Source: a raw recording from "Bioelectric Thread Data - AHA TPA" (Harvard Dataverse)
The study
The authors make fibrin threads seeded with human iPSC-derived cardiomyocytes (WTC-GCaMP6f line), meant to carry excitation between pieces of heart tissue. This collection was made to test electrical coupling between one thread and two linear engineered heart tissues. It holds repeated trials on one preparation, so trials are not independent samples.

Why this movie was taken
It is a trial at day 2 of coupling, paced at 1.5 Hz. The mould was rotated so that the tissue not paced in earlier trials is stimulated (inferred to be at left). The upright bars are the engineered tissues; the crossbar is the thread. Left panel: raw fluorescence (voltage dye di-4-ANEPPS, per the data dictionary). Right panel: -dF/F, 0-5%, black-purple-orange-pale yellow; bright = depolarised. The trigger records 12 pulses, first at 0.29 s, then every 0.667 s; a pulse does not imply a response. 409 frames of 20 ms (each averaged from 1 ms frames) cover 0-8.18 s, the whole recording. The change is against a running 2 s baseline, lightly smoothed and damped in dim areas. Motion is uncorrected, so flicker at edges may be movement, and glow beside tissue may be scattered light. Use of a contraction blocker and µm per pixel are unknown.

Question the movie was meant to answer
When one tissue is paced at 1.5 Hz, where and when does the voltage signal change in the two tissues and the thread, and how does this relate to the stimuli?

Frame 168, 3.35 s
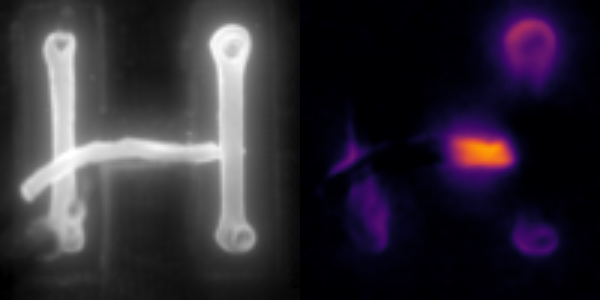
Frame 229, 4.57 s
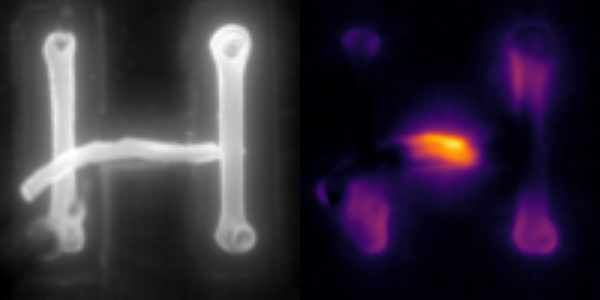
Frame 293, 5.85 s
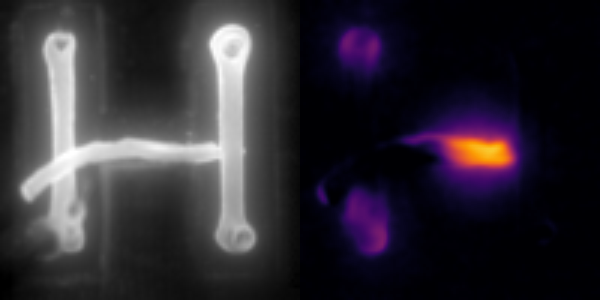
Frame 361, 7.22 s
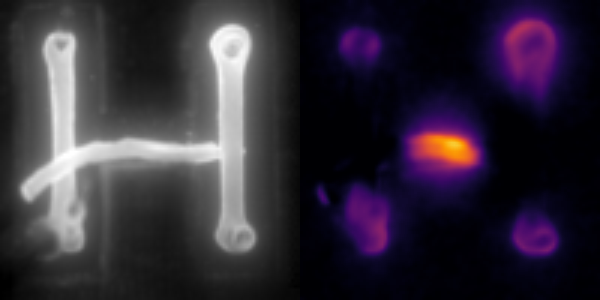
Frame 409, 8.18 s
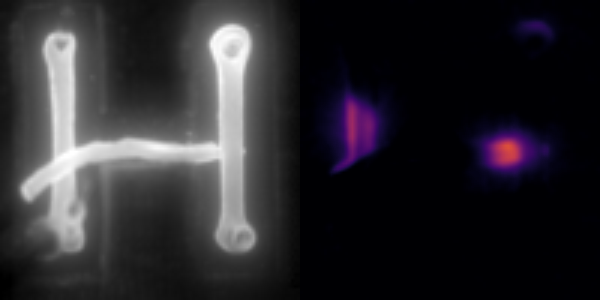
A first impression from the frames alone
Wenckebach-type block into the thread, with the missed beat passed on to the right tissue. At 4.89 s the left tissue fires on time, but the thread shows no strong wave. The bridge stays silent at 5.13 and 5.37 s, and the right tissue shaft is dark at 5.59 and 5.85 s. The kymograph of the bridge has one missing band, and the long interval (about 1.16 s, my reading) is shorter than two pulse periods, as expected when the first beat after a pause transfers faster. Delay before the drop had grown from about 0.11 to 0.16 s. A graft that conducts but acts as a rate filter is the main functional result of this movie. A refractory or weakly supplied thread entrance is inferred.

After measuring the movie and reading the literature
Paced graft thread drops beats after lengthening delays
When one strip of lab-grown heart tissue is paced at 1.5 beats per second, each beat takes longer to enter the living thread laid across it until one fails to enter, and the far tissue then misses that beat too; this happened six times in four trials on a single preparation.

A fibrin thread carrying human cardiomyocytes lies across one strip of engineered heart tissue and reaches a second. With the left strip paced at 1.5 Hz, excitation climbs that strip, enters the thread at the crossing, spreads to the free tail and along the bridge, and fires the right strip. The reader claimed that entry into the thread fails in a Wenckebach manner, and the pixels bear this out. What cannot be tested here comes first: no rate ramp, premature pulse, thread cut or second preparation exists, so the mechanism is inferred.

The left strip never misses. The delay into the thread grows, 91, 95, 104, 110, 124, 132, 147 ms, and the next beat does not enter. After the pause the delays are 31, 80, 108 and 147 ms. Timing from the pulse in the raw grey panel gives the same course. Across four 1.5 Hz trials there are six drops. In all six the strip fires while tail and bridge stay near silent, and the crossing shows only a small foot. In all four where the movie is long enough, the right strip misses the matching beat. One 0.5 Hz trial shows a fixed 20 ms delay and no drop. The pause shortens along the path, from 1228 to 1065 ms.

Before each trial's first drop, only the entry delay grows; the bridge and right-hand segments are flat. After the pause this is no longer true: those segments also lengthen for two or three beats. So the whole path depends on recovery, and the entry is where it fails.

Entry delay tracks recovery time (Spearman about -0.93, 40 beats, not independent). Five of six blocked beats had shorter recovery than any conducted beat. One did not, and it followed a delay of only 118 ms, so recovery time is not the only factor. Averaging to 40 or 60 ms does not alter the sequence, and the missing wave is present in raw grey, so neither averaging nor the running baseline produced it.

The best explanation is incomplete recovery at a weak contact. Refractoriness, low coupling and source-sink mismatch cannot be separated, and a failing tissue layer hidden under the thread remains possible.

The record reports only successful propagation, and I found no paper. The nearest result opened is the rabbit atrioventricular node, where a step-delay grows with stable conduction beyond it; human stem-cell sheets also show rate-dependent block at an isthmus. What is left as new is this sequence at an engineered thread contact, in one preparation: a new case of a known kind.

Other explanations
1. Missed or late left-tissue beat: excluded for 6 of 6 drops. Under 1%.

2. Display, baseline, averaging or motion artefact: a missing wave of 3-4% in the raw grey panel cannot come from the running baseline. Averaging to 40 or 60 ms leaves the sequence within 7 ms, so the original 20 ms averaging is not its source. No global shift; local motion was not measured. Under 2%.

3. Block in a tissue layer hidden under the thread rather than at the contact: tissue beyond the crossing fires on time, but a poorly coupled layer beneath the thread could not be seen. 10-15%.

4. Abrupt (Mobitz II) or random contact failure: disfavoured by growing delay before 6 of 6 drops. About 2%. The one drop in 059 after only 118 ms leaves room for a random component.

5. Independent pacemaker in the thread: disfavoured. Tail and bridge both start from the crossing, delays reset after the pause, and 0.5 Hz pacing gives fixed lag. About 2%.

6. Right tissue failing by itself: disfavoured; it misses only beats absent from the bridge (4 of 4 testable drops). About 1%.

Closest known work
Nearest: PMC10154624 (opened at matched passages). Optical mapping with di-4-ANEPPS of the rabbit AV node: the atrium-to-node step-delay grows (26 to 89 ms) while the node-to-His delay stays stable (20-23 ms), until a beat fails. Same form as the first runs here. Differs: native node, fast pacing, no graft.

PMC6610482 (opened at matched passages): hiPSC atrial-like sheets with an isthmus; conduction delay, intermittent regional block and 2:1 block at 6-7 Hz. Same: engineered human cells, rate-dependent block near a geometric junction. Differs: one continuous sheet; no Wenckebach hit in the search of the text.

PMC4498815 (opened at matched passages): maximum capture rate of human grafts on rat hearts. Same: rate limit of graft coupling. Differs: calcium signal, no beat-by-beat delays in passages read.

PMC7523067 (opened at matched passages): 1:1 coupled or uncoupled hESC-CM grafts.

PMC6004416 (opened at matched passages): cardiomyocytes on fibrin microthreads, conduction velocity only.

PMC10528042 (opened at matched passages): fibrin fibres meant for AV block; no conduction test in passages read.

Left as new, on this limited search: a beat-by-beat Wenckebach sequence at the contact between engineered tissue and a cell-seeded thread, with the drop passed to a second tissue. Wenckebach periodicity from slow recovery at a weak junction is textbook knowledge.

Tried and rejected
Recovery time as sole cause: strong correlation but not one curve; post-pause beats are slower at the same recovery time, and one of six blocked beats overlaps conducted ones. Diastolic interval narrows but does not remove the overlap. Growth confined to the entry: held in first runs, rejected for post-pause runs. 057 and 058 as duplicates (display correlation 0.998): rejected by independent noise. Contamination of the left-tissue reference by thread light: present, but pulse-referenced raw timing gives the same result. Averaging as source: rejected at 40 and 60 ms bins. The missed beat belongs to the pulse at 4.29 s, since tissue above the crossing answers about 0.43 s after each pulse. Late humps in the right crossing region were not interpreted because thread glow overlaps.

